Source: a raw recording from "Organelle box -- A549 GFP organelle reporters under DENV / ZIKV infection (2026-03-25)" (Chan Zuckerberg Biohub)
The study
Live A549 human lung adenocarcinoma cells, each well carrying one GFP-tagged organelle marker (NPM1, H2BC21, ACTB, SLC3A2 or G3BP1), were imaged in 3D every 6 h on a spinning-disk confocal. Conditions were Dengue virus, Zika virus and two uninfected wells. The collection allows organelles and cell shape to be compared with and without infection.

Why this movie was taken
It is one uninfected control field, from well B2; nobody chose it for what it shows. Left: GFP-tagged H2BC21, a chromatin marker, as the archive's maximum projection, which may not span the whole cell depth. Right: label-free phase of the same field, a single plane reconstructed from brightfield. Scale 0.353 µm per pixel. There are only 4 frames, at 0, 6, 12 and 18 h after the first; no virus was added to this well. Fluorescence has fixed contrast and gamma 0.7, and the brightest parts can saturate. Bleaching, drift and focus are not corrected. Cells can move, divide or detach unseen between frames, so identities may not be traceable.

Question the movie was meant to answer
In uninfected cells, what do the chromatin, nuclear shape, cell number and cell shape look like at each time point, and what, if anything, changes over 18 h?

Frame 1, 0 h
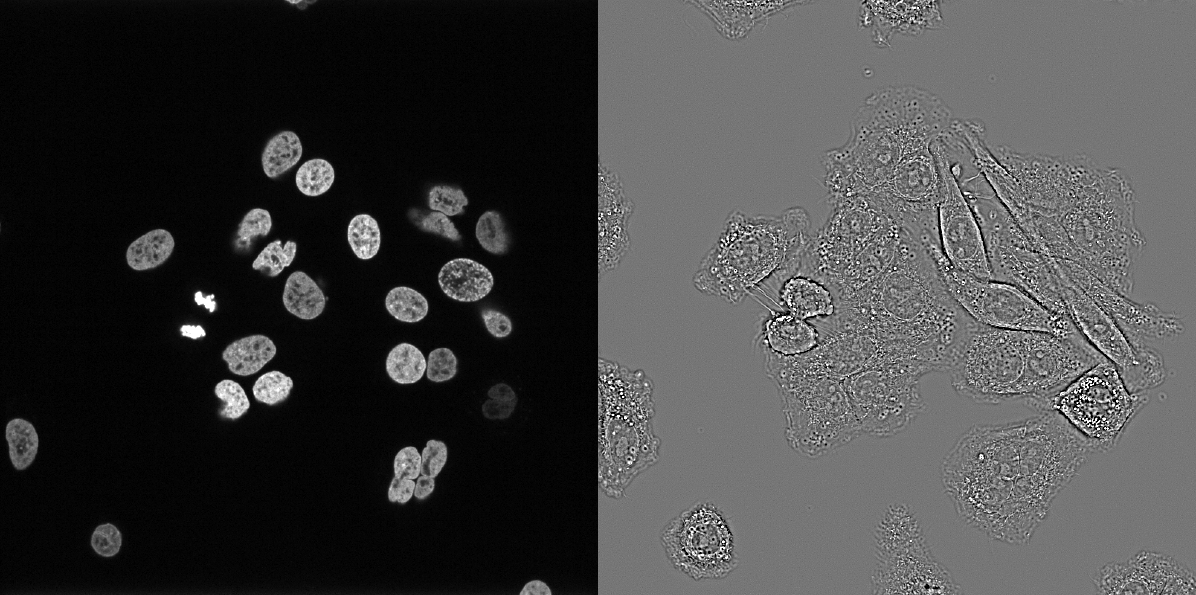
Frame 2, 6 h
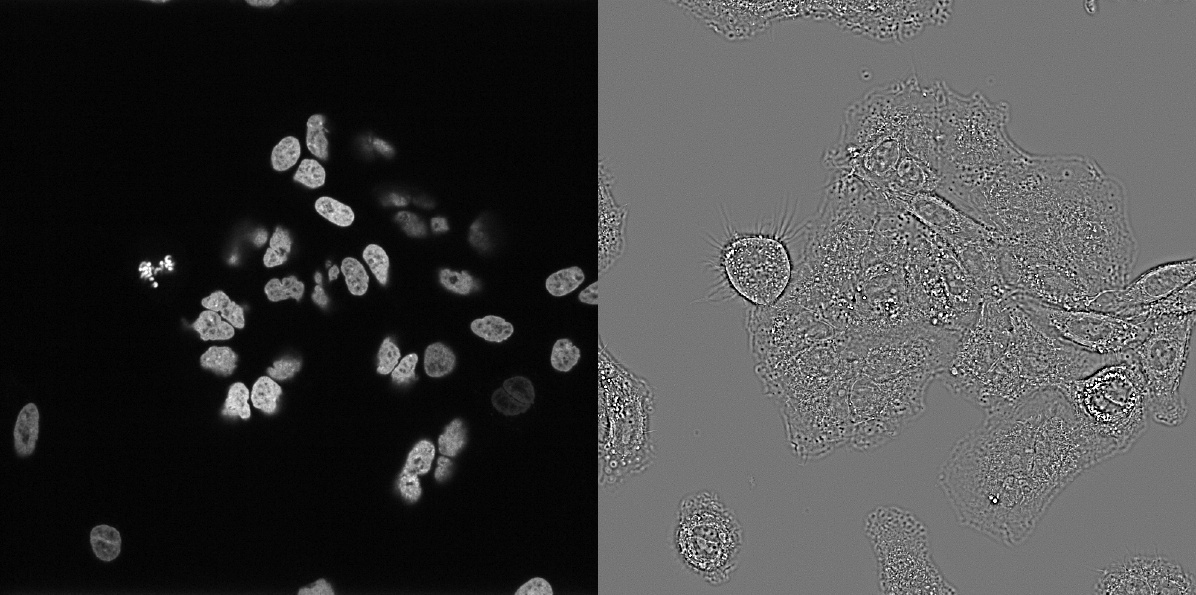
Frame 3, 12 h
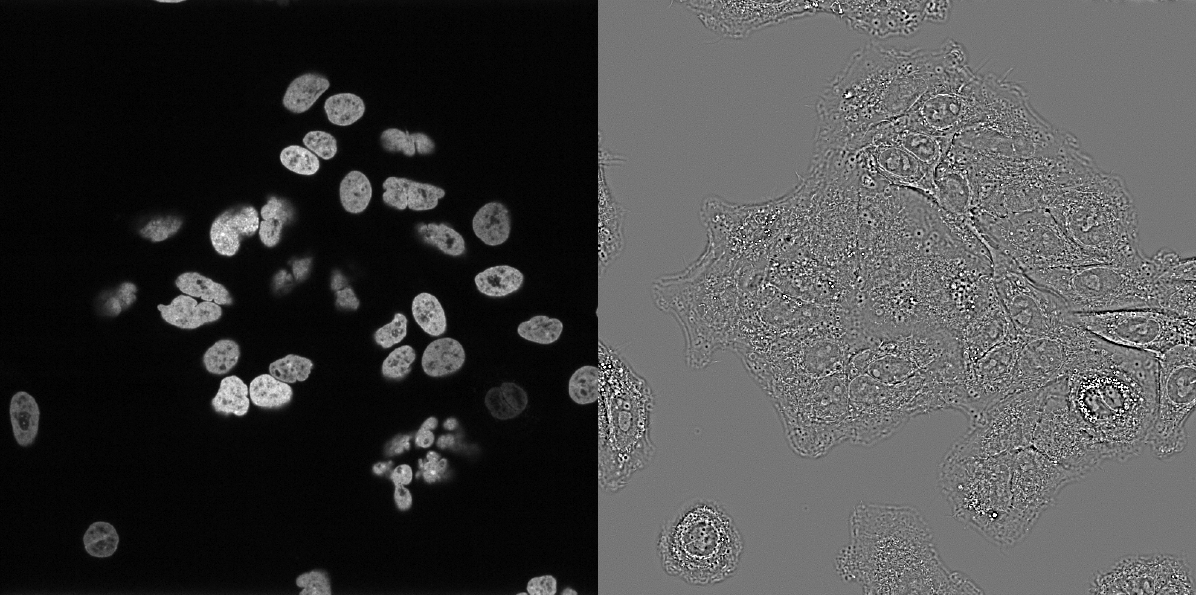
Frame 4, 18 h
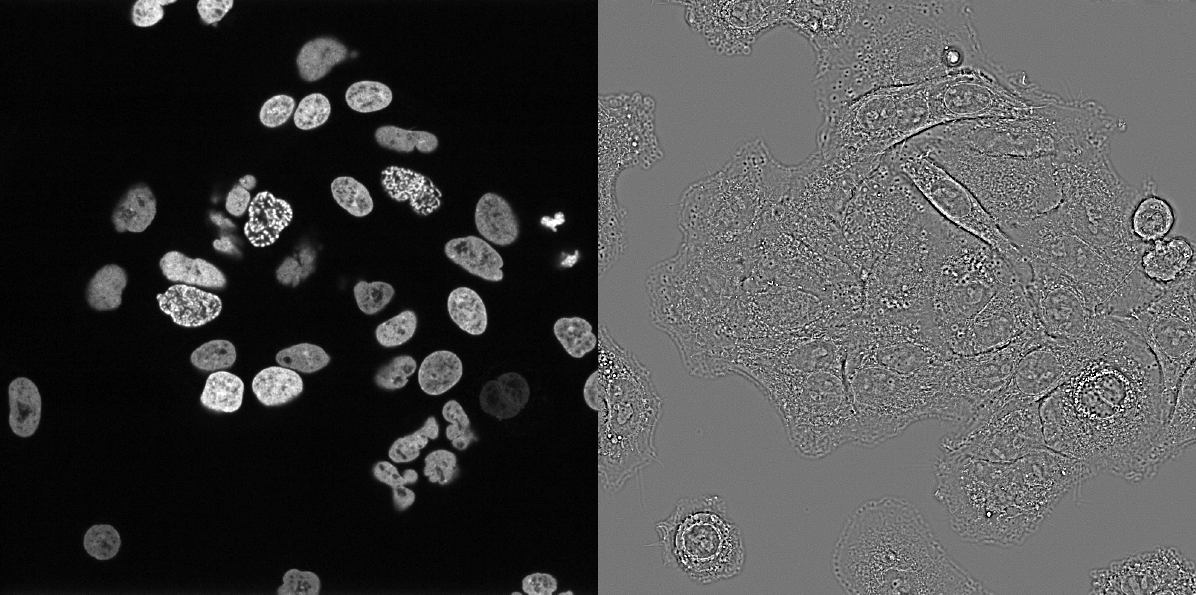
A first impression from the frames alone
A four-part nucleus breaks into about ten small bodies in separately bounded cells, then reappears as fewer, larger, lobed nuclei. The four parts abut at 0 h and are drawn into two pairs at 6 h. At 12 h about ten small chromatin bodies lie in roughly four groups, and new boundaries cross the formerly single cell. At 18 h the bodies are fewer, larger and lobed, their total H2B signal is higher, and the cells are still flat. Multinucleate cells often divide on multipolar spindles, and missegregated chromosomes can form separate nuclei. Survival for at least 6 h, with apparent consolidation and signal gain, is less expected. Fragment fusion, continued histone loading or DNA replication in the fragments, and better depth capture are all possible.

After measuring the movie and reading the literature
One multinucleate cell apparently becomes four lobed-nucleus cells
In an untreated lung-cancer culture, one flat area with four abutting nuclear bodies was found six to twelve hours later as four groups in separate-looking cells, most simply a multi-way division that was not itself filmed, and better focus explains much of the apparent later merging and brightening.

First, what could not be tested. No mitosis of this cell was filmed, there is no spindle, membrane or lamina label, and my attempt to score cell boundaries in phase failed its own positive control. The division below is therefore inferred from one cell.

What is seen: a flat outline holds four abutting nuclear bodies at 0 h and two pairs at 6 h. At 12 h lines visible by eye cross the old cytoplasm and chromatin lies in four groups; at 18 h four domains each hold one group of larger lobed nuclei. The simplest biology is that a multinucleate, presumably polyploid, tumour cell divided multipolarly between 6 and 12 h (0.65). Its chief rival is two binucleate neighbours each dividing once (0.22): the seams between nuclei at 0 and 6 h are as dark as the later boundaries, although no continuation past the nuclei was seen. One other movie of five, from another uninfected well, holds a similar-looking case, but a dark line between its two starting nuclei leaves the same ambiguity.

Did separate bodies fuse? Of five within-group gaps at 12 h, three keep 0.36-0.68 of the dimmer lobe's signal and may be lobes or overlap; two, at 0.14 and 0.16, look separate and are continuous at 18 h. The maximum projection, which may not span the cell, could hide or create joins, so it could have produced part of the apparent merging. Body counts vary with method, and the second case does not show fewer components from 12 to 18 h.

Is the brightening special? Not in this field: target x1.42, rest of field x1.42, nine isolated nuclei median x1.39. The blurriest group rises x2.55 and the sharpest x1.05, favouring focus and depth, though two groups break the order. In the other well the total halves in the blurred 6 h frame and then returns to its 0 h value. Against focus alone: overall edge sharpness did not improve at 18 h, and the target ends at 1.52 times its starting signal, so growth or replication may add. Fragment-specific replication has no support. Rosette nuclei in a Zika well kept detached bodies for hours; that well is infected, so it only shows that consolidation is not universal.

The record has no paper. Multipolar division of polyploid cancer cells, including untreated ones, is well described; the nearest paper opened is PMC6721694, with H2B-GFP and lung-carcinoma examples in PMC2289843 and PMC3071733 and nuclear fusion in giant cancer cells in PMC9957731. What remains new is only a weak lead to interphase merging.

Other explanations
(1) Two abutting binucleate cells, each dividing in two: 0.22. For: two pairs at 6 h; dark seams between nuclei at 0 h (54.7-59.6) and 6 h (66.7) are as dark as 12 h boundaries (46.5-69.6); a similar line in the A2 case. Against: 0-6 h seams are not seen to continue past the nuclei (76.4, 85.0, 94.4), though the score is weak.
(2) Amitotic fragmentation with cell partition: 0.07. Against: simultaneous new boundaries; not excluded, since mitosis was not filmed.
(3) Replacement or invasion by other cells: 0.03. Against: preserved outline.
(4) Apoptotic fragmentation: 0.03. Against: flat cells, interphase texture, no saturation, larger nuclei 6 h later.
Sub-question, fewer/brighter at 18 h: (a) better focus/depth plus ordinary growth of joined lobes 0.75; (b) real interphase fusion of at least one separate body 0.2 (UL, UR gaps 0.14, 0.16); (c) fragment-specific replication/histone loading 0.05.

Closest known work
Nearest: PMC6721694 (opened in excerpts): live MGC-803 and MCF-7; even unheated, fusion-derived polyploid cells mostly divide multipolarly (70.6%, 90.9%), and it cites 97% of binuclear HeLa forming tri- or tetrapolar spindles. Same: polyploid cancer cell to several daughters. Differs: other lines, mitoses followed; passages read do not follow daughter nuclear lobes.
PMC2289843 (excerpts): H2B-GFP HEK293 tri- and tetrapolar divisions, uneven chromatin. Same: H2B readout. Differs: segregation focus.
PMC3071733 (excerpts): human non-small-cell lung carcinoma HK2, 2.37% of control divisions multipolar; fates include cell fusion at telophase/cytokinesis. Same: lung tumour line. Differs: chrysotile study.
PMC9957731 (excerpts): polyploid giant cancer cells, multipolar endomitosis, nuclear fragmentation and nuclear fusion. Differs: carcinoma organoids, days.
PMC7502055 (excerpts): HeLa-H2B-GFP; most micronuclei persist, a minority reincorporate at mitosis; fusion of nuclei scored. Speaks against interphase merging being usual.
Left as new: only possible interphase merging after spontaneous multi-way division, untested here. PMC3208627 seen only as a search opening.

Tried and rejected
Dark-line score for cell boundaries: failed its positive control, so absence at 0-6 h is not a measured negative; ridge-length search dominated by cell edges and texture. Global-threshold body count (1-7) rejected. First ROI clipped the upper-right nucleus at 18 h (1.10 M) and was redrawn. Whole-target edge sharpness was flat (4.9, 4.55, 4.78, 4.55) and did not show a focus change at 18 h: this goes against the focus account; only the faint-halo measure shows it. Total H2B as DNA dose rejected: matched-nucleus medians run 0.68-2.28 between frames. In the A2 candidate local components go 2, 6, 3, 5, so 12->18 h consolidation is not reproduced by that count. Field brightening from 12 to 18 h is particular to this movie (other five 0.68-1.09).

